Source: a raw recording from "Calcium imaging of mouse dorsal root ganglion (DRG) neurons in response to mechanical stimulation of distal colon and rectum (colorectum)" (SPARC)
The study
Colorectum, spinal nerves and T12 to S1 ganglia are removed together from mice and kept in warm Krebs solution. The colorectum is distended, sheared by fluid flow or perfused with chemicals while a whole ganglion is filmed, to characterize colorectal sensory neurons and map their positions.

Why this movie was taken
It is one of many routine recordings and may be uneventful. It shows the T12 ganglion of a 19.7-week female, zymosan group (not explained in the record). VGLUT2 sensory neurons express GCaMP6f, brighter when calcium rises; few of a ganglion's neurons serve the colon. The stimulus, read from the file name, is mucosal shear; onset times are not recorded. Top: widefield fluorescence, reduced in size. Bottom: the same field aligned, each spot's rise over baseline relative to its surroundings (black none, white 4%), lightly smoothed. It hides whole-field changes; focus shifts, movement or debris can light it up, and rings or crescents are probably dust. 175 frames, 0 to 34.8 s, one in 12 of 2100 kept, so brief events can be missed. Scale not recorded; the record's pixel size and frame rate do not fit this file.

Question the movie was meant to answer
Do any neurons in this ganglion change calcium during the recording with mucosal shear, and if so where and when?

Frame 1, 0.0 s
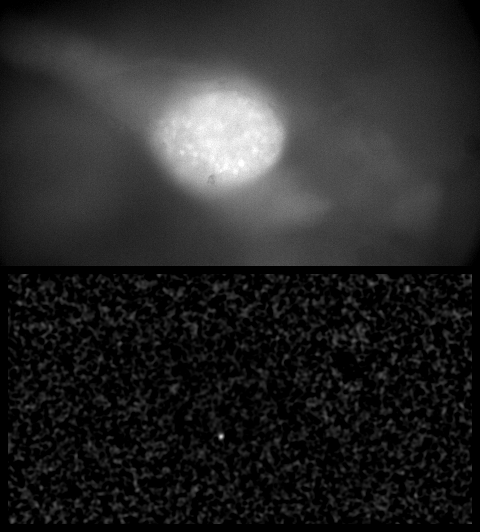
The T12 ganglion houses the cell bodies of sensory neurons, each sending one axon branch to the periphery and another toward the spinal cord. It appears as a bright oval packed with GCaMP6f-expressing VGLUT2 somata, with dimmer, out-of-focus tissue leaving both ends, probably the nerve and root. Only a small minority of these neurons should have endings in the colorectum. When flow shears the mucosa, mechanically gated channels in sensitive endings can depolarize them. Spikes then travel to the ganglion, and where they invade a soma they open voltage-gated calcium channels, so GCaMP6f brightens. In other preparations these transients rise quickly and decay over about a second or more. The experiment asks which somata, if any, do this here.

At the start, almost the whole ganglion is quiet relative to baseline. The differing brightness of resting somata probably reflects indicator level, resting calcium and depth rather than firing. One compact, roughly soma-sized spot stands above baseline, among the bright somata near one margin of the ganglion. It is probably a single neuron with raised calcium, either spontaneously active or already responding; with shear onset unknown, these cannot be separated. A dark speck lies close by, so a movement artefact remains possible until the spot's time course is seen.

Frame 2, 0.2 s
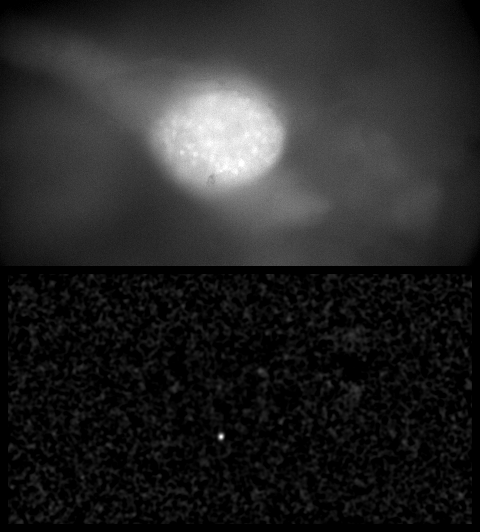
The same single neuron near the ganglion's margin still holds its calcium above baseline, and its signal is slightly stronger than at the start. It stays compact and in the same place, and no other soma stands above its own baseline. That persistence rules out one-frame noise and favours calcium confined to one cell body. Ganglion movement would more likely have produced paired bright and dark edges around several bright somata, and none are seen.

The small increase is close to what frame-to-frame variation could give, so it is only a hint that calcium is still entering. If it is real, the neuron is probably still firing, or the slow indicator is near the peak of a transient that began before or around the first frame. A bright soma immediately beside it, on the side away from the dark speck, may also be gaining a little fluorescence, but from a level too low to register as raised. Nothing yet ties this activity to shear. The rest of the ganglion remains quiet.

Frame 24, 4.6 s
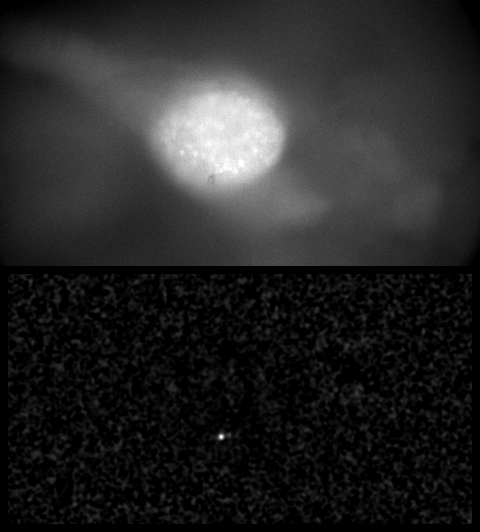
The first neuron holds a steady, raised calcium signal, while the soma immediately beside it makes one brief calcium rise and then begins a second, lasting one. The neighbour brightens by about 3 to 4% between 0.2 and 0.8 s, decays over the next second and a half, and stays low until about 3.2 s. That course suits a short burst of spikes followed by calcium clearance. From about 3.4 s it brightens again, by roughly 5% within a second, and stays up to 4.6 s, as expected if spikes now recur before calcium can be cleared. It starts below its own average level, so in the rise-over-baseline view it shows only as a faint dot from about 4.2 s.

The first soma's plateau, with no clear decay over more than four seconds, makes a single slow transient unlikely. It is probably firing steadily enough to balance extrusion, or has a maintained high calcium level. The two cells change at different times, and the ganglion and the nearby speck stay still, so movement or shading is a poor explanation for either.

A weaker spot on the side toward the nerve or root, over another soma, is clear at 3.6 to 3.8 s and almost gone by 4.6 s. It rises above the background flicker and could be a small transient. Nothing ties these changes to shear, because flow timing is unknown.

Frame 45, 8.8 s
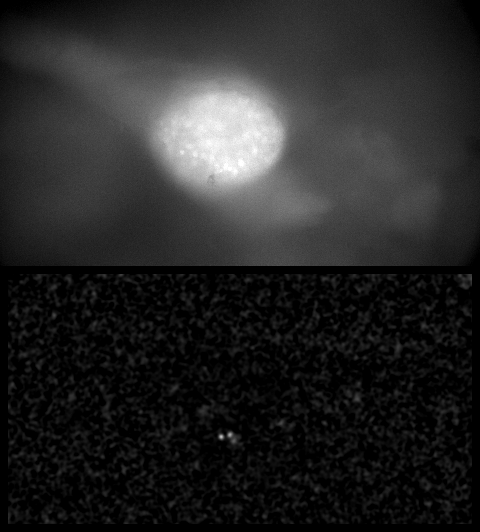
The second neuron, beside the steadily raised soma, continues to load with calcium and now stands clearly above its baseline. Its signal, faint at 4.6 s, strengthens most from about 7.0 s and nearly matches the first by 8.8 s. The climb is more gradual than a single spike-evoked transient, so the cell is probably firing repeatedly. Shear could drive that, but so could spontaneous activity.

A third, weaker spot appears from about 8.0 s on the far side of the second soma, and is still growing at 8.8 s. It is probably another neuron of the same cluster starting to fire. The first soma falls by about a quarter from 7.4 s as these neighbours brighten. The ganglion shifts by far less than one cell's width and the nearby speck keeps its shape, so neither easily explains opposite changes in adjacent cells. Coupling between neighbouring neurons, reported in injured or inflamed ganglia, would tend to raise them together and gets no support from this.

The soma toward the nerve or root is active again. Its signal waxes and wanes from 4.8 s, peaks near 7.8 s at close to the second neuron's level, and has largely faded by 8.8 s. It is somewhat diffuse, as expected of a cell slightly out of focus, but too strong to dismiss as flicker. Most somata remain quiet.

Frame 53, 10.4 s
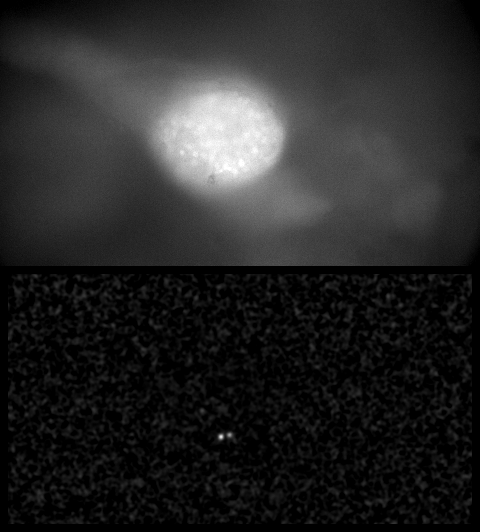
A third neuron in the marginal cluster makes a brief calcium rise, while the two beside it stay raised. Its spot is strongest at about 9.2 to 9.4 s, falls sharply by 9.8 to 10.0 s and is almost gone at 10.4 s. A rise over a little more than a second and a similar fall suit a short train of spikes followed by calcium clearance, at a size of only about 2%.

The first soma sags until about 9.8 s and then recovers its lead by 10.4 s, while the second peaks near 9.6 s and eases slightly. If this is calcium, the first neuron is still maintaining its raised level, while in the second entry and extrusion are close to balance.

A faint streak along the ganglion's margin near 9.6 s and a dim glow in tissue outside show that something shifts slightly. The third spot, however, is compact, separate from the streak and has no dark partner at its edge, and the ganglion itself scarcely moves, so calcium in one soma is the likelier reading. Activity limited to a few adjacent cells gives no clear sign of a shear-evoked response.

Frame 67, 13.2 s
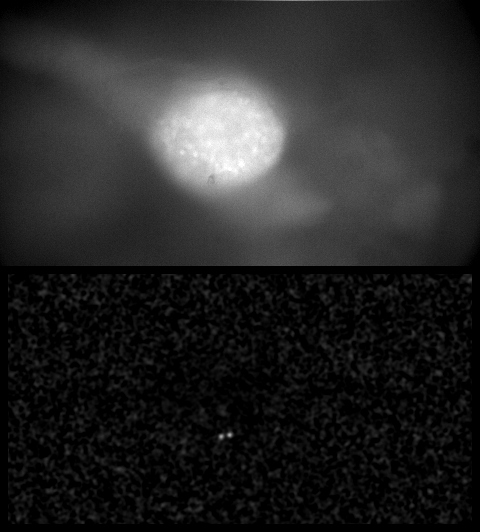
The same two neighbouring somata remain the only sites clearly above baseline, and the balance between them shifts again. The first holds its lead until about 11.8 s, then dims modestly, while the second stays nearly level and matches or slightly exceeds it by 12.8 to 13.2 s. If this is calcium, each neuron is probably firing at its own slowly varying rate. Entry and extrusion stay nearly balanced in the second cell, while extrusion is slowly gaining in the first.

The exchange of lead comes mainly from the first cell's decline and does not need any shared cause. The dark speck beside the cluster keeps its shape and the ganglion hardly moves, so changing shade or tilt has little support here. Neither cell shows the sharp rise and decay expected of a discrete burst.

The third soma of the cluster has returned to baseline by about 11.6 s, and no other joins. There is still no visible recruitment that would suggest a shear response, although flow may not have started.

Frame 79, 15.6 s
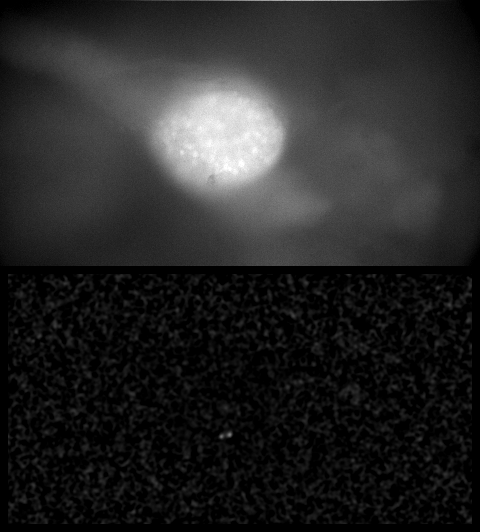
The first marginal neuron loses about 40% of its remaining signal, and the second follows later and less. The first falls steadily to about 14.4 s while the second is still level. The second dims by about a quarter from 14.6 s, and by 15.6 s it is slightly ahead, with both still above baseline. If this is calcium, firing has probably slowed first in one cell and then in the other, so that extrusion outpaces entry. The decline is shallow and uneven, unlike the smooth decay after a burst ends. Because the two falls start about a second apart, a shared focus change explains them poorly, and the view that each cell varies at its own rate still stands.

A faint mark near the emerging nerve or root appears from about 14.0 s, is strongest at 14.6 s and weakens by 15.6 s. It lies at the ganglion's edge, apart from the soma that was active on that side before 9 s, and no resolved cell body sits there.

A thin streak at the opposite margin shows briefly at 15.2 s, and a faint, broad glow outside the ganglion has shifted by 15.6 s. Somata do not move like that, so it is probably drifting out-of-focus material. Nothing yet resembles a response to shear.

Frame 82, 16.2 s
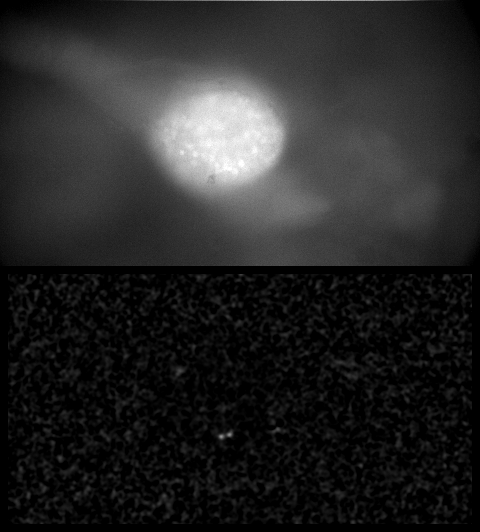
The two marginal somata stay above baseline and regain a little of the signal they had lost, becoming distinct again from about 15.8 s and nearly equal by 16.2 s. Most of the recovery is in the first cell, which gains about a third between 15.6 and 16.0 s, while the second gains only about a tenth. If this is calcium, the first neuron has probably fired a few more spikes on top of its slow decline. The preceding fall should therefore not be read as the end of activity. The rise is small, and a slight contribution from movement cannot be excluded.

Two faint marks strengthen together at 16.0 s and persist at 16.2 s on opposite margins of the ganglion, the one near the emerging nerve or root seen earlier and the thin streak or crescent. Their joint appearance at edges probably reflects slight movement or dust rather than two newly active neurons, although the more compact one could be a weak somatic rise if it grows. No clear recruitment by shear is visible.

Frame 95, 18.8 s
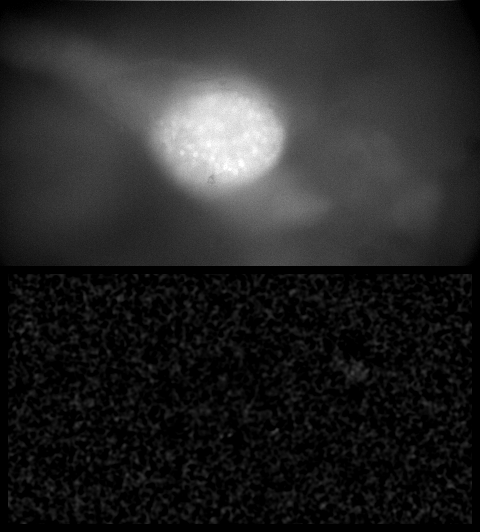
Both marginal somata now fall almost to baseline in the rise-over-baseline view, the lowest they have been since the second site rose. They weaken from about 17.0 s, and the one nearer the dark speck dims first. It partly recovers at 18.0 s, then by 18.8 s only a trace of either remains. If this is calcium, firing has probably stopped or slowed sharply, letting pumps and exchangers clear what had entered. A fall over about two seconds is plausible for that, and in the first cell it continues a decline that began near 12 s.

The second cell is harder to read. It is so bright in the raw fluorescence that its level is clipped, and there it changes little. The broad glow outside the ganglion strengthens over the same interval, and the ganglion itself begins a slight sideways shift near 18.4 s, far smaller than a cell. Movement may therefore add to the last part of the fall.

The compact mark near the nerve or root fades by about 17.6 s without growing, so it gives little support for a weak somatic response. The thin marginal streak flickers but stays edge-like. No neuron is clearly recruited, and with shear timing unknown this decline cannot be linked to flow stopping.

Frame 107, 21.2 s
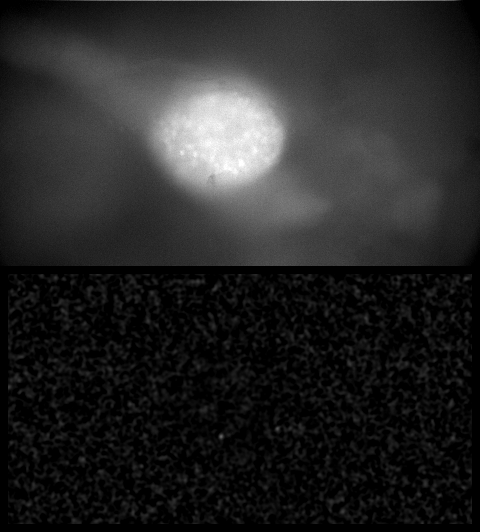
Both marginal sites return after their near-loss, but not together, so the fall at 18.8 s was a pause and not a lasting return to rest. The second soma, farther from the dark speck, climbs from near baseline at 19.2 s to a peak at 19.8 s and is almost gone again by 21.0 s. A rise in about half a second and a decay over about a second look like a short burst of spikes and its clearance. The first soma rises less, peaks about a second later at 20.8 s, and is the only one standing out at 21.2 s. If this is calcium, the two cells have fired separate brief bursts.

The second cell's rise is not free of optical doubt. Between about 19.4 and 20.4 s the tissue outside the ganglion dims by about 2%, the thin streak along another margin is at its strongest, and the ganglion has just shifted slightly. Something in the preparation moved at that moment, perhaps the flow itself disturbing the tissue, although nothing records it. The first cell's later peak comes after the disturbance has passed. The broad glow outside disappears after about 20.4 s. No other soma is clearly recruited, so a shear response remains undemonstrated.

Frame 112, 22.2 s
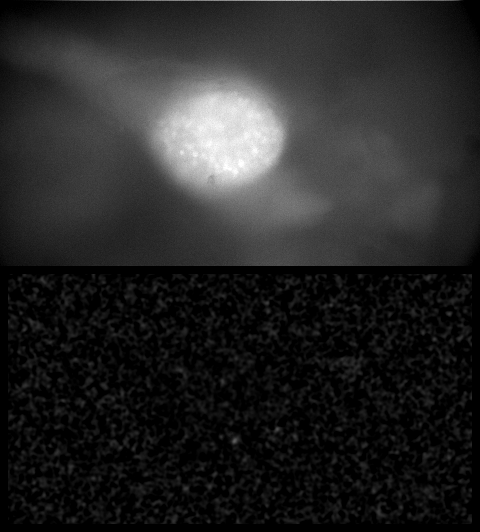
A different cell of the marginal cluster now becomes active, the third soma, which last rose near 9 s. The first soma, alone above baseline at 21.2 s, fades to a trace by about 21.8 s. At about 21.6 s a new spot appears beyond the second soma, still farther from the dark speck, and by 22.0 to 22.2 s it clearly leads. The second soma, which lies between them, stays close to baseline throughout. If this is calcium, firing in the first cell has slowed enough for extrusion to win, while a burst has opened calcium channels in the third. A rise of about 2% within half a second is fast enough for GCaMP6f.

The first and third somata are not adjacent and the cell between them does not change, so a tilt or sideways shift trading light between neighbours is unlikely. The broad glow outside the ganglion returns faintly at 22.0 s, which is a reason for caution, but the new spot is compact with no dark partner. A faint point at another ganglion margin persists without clear growth and may be an edge effect. Nothing links this onset to shear.

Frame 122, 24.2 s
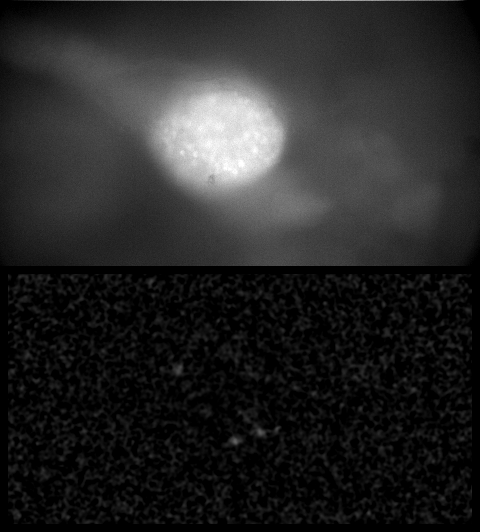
Calcium is now probably raised in the third soma of the marginal cluster, and a new site farther along the margin has begun to rise. The third soma weakens slightly from 22.6 to 23.2 s, then recovers by 23.8 s and is broader at 24.2 s, as if it keeps firing. The first soma, raised since the recording began, has sunk to baseline by about 24.0 s, completing a slow decline. The new patch is quiet until about 23.4 s, gains roughly 2% by 24.0 s and nearly matches the third soma at 24.2 s. That onset is fast enough for GCaMP6f and suggests that another neuron has started to fire.

The new patch runs into the thin marginal streak, which counsels caution. It is, however, broader and rounder than the streak, lies inside the ganglion's edge and is wholly bright. The streak has a dark partner and so behaves like a shifted edge or dust. On the opposite side, the mark near the emerging nerve or root has returned since 22.8 s. It lasts longer than flicker, but a similar mark at 16.0 s faded without growing.

The glow outside the ganglion comes and goes, so some drift continues. Most somata stay quiet, and with flow timing unknown these rises cannot be assigned to shear.

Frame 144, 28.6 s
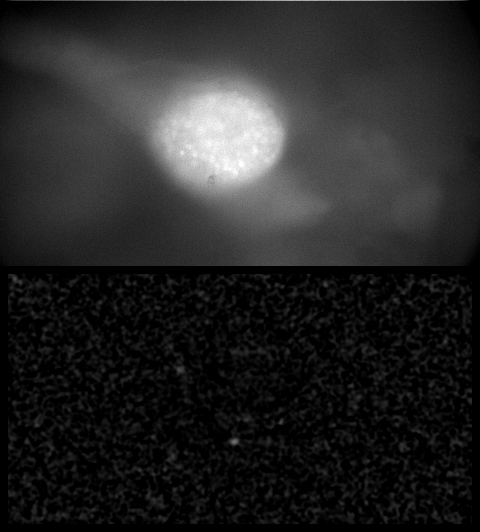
The newer patch along the ganglion's margin gives one of the clearest neuron-like transients in the recording. It peaks at about 24.8 s as a compact, soma-sized spot roughly 3% above its surroundings, dims by 25.6 s and is gone by about 26.2 s. A short burst probably opened voltage-gated channels, and extrusion then cleared the load within about a second and a half, which suits GCaMP6f. The adjoining streak is weak while the patch peaks, and the ganglion does not jump, so movement alone explains it poorly, although a glow outside is present at the same time.

The second soma of the cluster also returns, rising from 24.6 s to a plateau at 25.2 to 26.0 s, and lies side by side with the third until it is lost by about 28.4 s. The third soma dips almost to baseline at 26.2 s, recovers by 27.0 s, is strongest near 27.6 s and remains alone to 28.6 s. Neighbours rising and falling at different times point to separate local causes, probably separate bouts of firing. The mark near the nerve or root persists without growing. With flow timing unknown, none of this can be assigned to shear.

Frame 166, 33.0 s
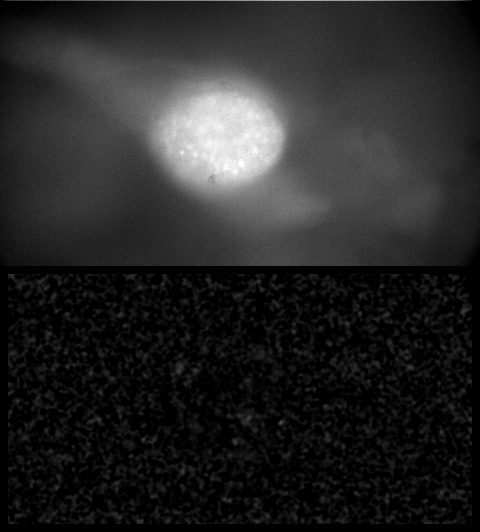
The third marginal soma holds its raised signal for some three more seconds and then loses it, while the second sinks well below its earlier level. The third stays compact and fairly steady from 28.6 s, lifts slightly near 31.0 s, weakens from about 31.8 s and is only a trace at 33.0 s. If this is calcium, repeated firing probably kept entry balanced against extrusion, then slowed or stopped, letting pumps and exchangers clear the soma within one to two seconds. Over the same period the second soma's raw fluorescence drops by about 4% between roughly 28.5 and 31 s, back toward where it stood before its lasting rise near 3.4 s. This is hidden in the rise-over-baseline view. A long bout of raised calcium in that cell has probably ended.

The speck does not change and the ganglion moves very little, so shading and position are weak explanations for either fall. Slow focus drift remains possible. A broad, faint patch deeper in the ganglion appears by 29.4 s and lingers, the mark near the nerve or root blurs by 33.0 s, and the glow outside the ganglion is briefly stronger at 31.6 s. None resembles a sharply rising somatic transient. No new neuron is clearly recruited, so a shear response is still undemonstrated.

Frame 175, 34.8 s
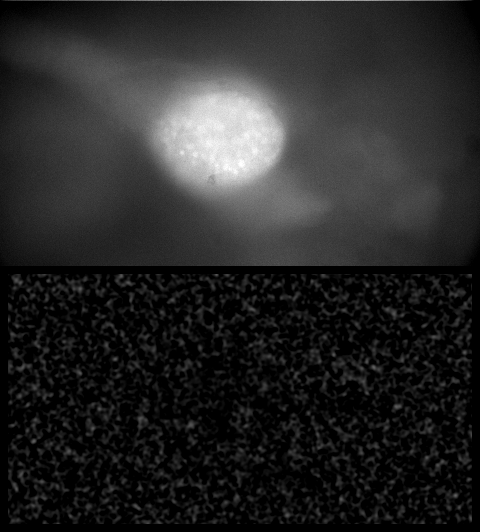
A different soma-sized site, among the isolated bright cells on the side of the ganglion toward the nerve or root, begins a calcium rise just before the recording ends. A diffuse patch there at 33.2 s gives way to a compact spot that strengthens from 34.0 s, is clearest at 34.4 to 34.6 s and is still raised by about 2% at 34.8 s. It is less conspicuous in the last frame only because that frame is noisier. A few spikes probably opened calcium channels, but the recording stops before any decay can be seen. The ganglion shows no matching shift, so a focus change is the weaker explanation, though not excluded.

The second soma of the marginal cluster brightens again, by about 3% from 33.0 s to the end, although it stays below its own baseline and so does not light up. The third fades to baseline and the first stays there. The mark near the nerve or root sharpens at 33.6 to 33.8 s and fades again.

Overall, three neighbouring neurons, and probably a few elsewhere, had fluctuating calcium in this recording, at different times and without a common onset. That looks more like ongoing activity than recruitment by one stimulus. Without flow timing a shear response is neither shown nor excluded.

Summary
T12 sensory neurons carry signals from peripheral endings toward the spinal cord; thoracolumbar ganglia supply the colorectum through the splanchnic nerves (PMC6288476). Shear can open mechanically gated channels in colorectal endings, and where the resulting spikes invade a soma, calcium enters and GCaMP6f brightens.

Most somata stayed near baseline. Three neighbouring somata in one marginal cluster changed, at different times. The first was raised from 0.0 s and declined slowly, reaching baseline by about 24 s. The second rose briefly at 0.2 to 0.8 s and decayed, rose again from 3.4 s, stayed up with interruptions to about 28 s, dropped by 31 s and began to rise again after 33 s. The third rose briefly at 8 to 10 s, then was raised from about 21.6 to 32.5 s. Elsewhere, a soma toward the nerve or root waxed and waned until about 9 s, a patch farther along the margin rose and fell between 23.6 and 26.2 s, and one more site was rising at the end. Firing and calcium clearance explain this best. The nearby dark speck never changed and movement was far smaller than a cell, although slow focus drift is not excluded.

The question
Yes for calcium change, no for shear. The three cluster somata are the best candidates, shown at 0.0 s (first), 10.4 s (first and second) and 28.6 s (third). The patch at 24.8 s and the site at 34.4 s are weaker candidates, because each was seen to rise only once. Changes are small, about 2 to 9% of local brightness. They have no common onset, the first site was raised when recording began, and shear onset is unknown, so none can be assigned to shear. In a distension recording of the same ganglion, the first and third cluster cells, the soma toward the nerve or root and the late site also fluctuated, which suggests ongoing or non-specific activity. Brief responses could fall between sampled frames, and whole-field changes are hidden.

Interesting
1. Three adjacent somata were active, but mostly at different times (3.4, 9.2, 21.6 s). Gut inflammation increases coupling of satellite glia around neurons (PMC4602093), yet the fluctuations of the first two cells were uncorrelated, which argues against strong coupling. Moderate confidence. Record at full rate, then repeat with a gap-junction blocker and a calcium-insensitive reference fluorophore.

2. The first soma declined over some 20 s. It could be recovering from earlier stimulation, or its ongoing firing could be waning; mucosal afferents are usually silent at rest (PMC6288476), while intracolonic zymosan produces colorectal hypersensitivity in mice (PMC3477568). The decline is certain, its cause is not. Record a long pre-shear baseline, compare with saline controls, and test whether blocking spikes removes it.

3. At 19.4 to 20.4 s the tissue outside dimmed, an edge streak peaked and the second soma rose together. This could be the flow disturbing the preparation, a muscle contraction, or chance. Low confidence. A recorded flow or pressure trace would settle it.

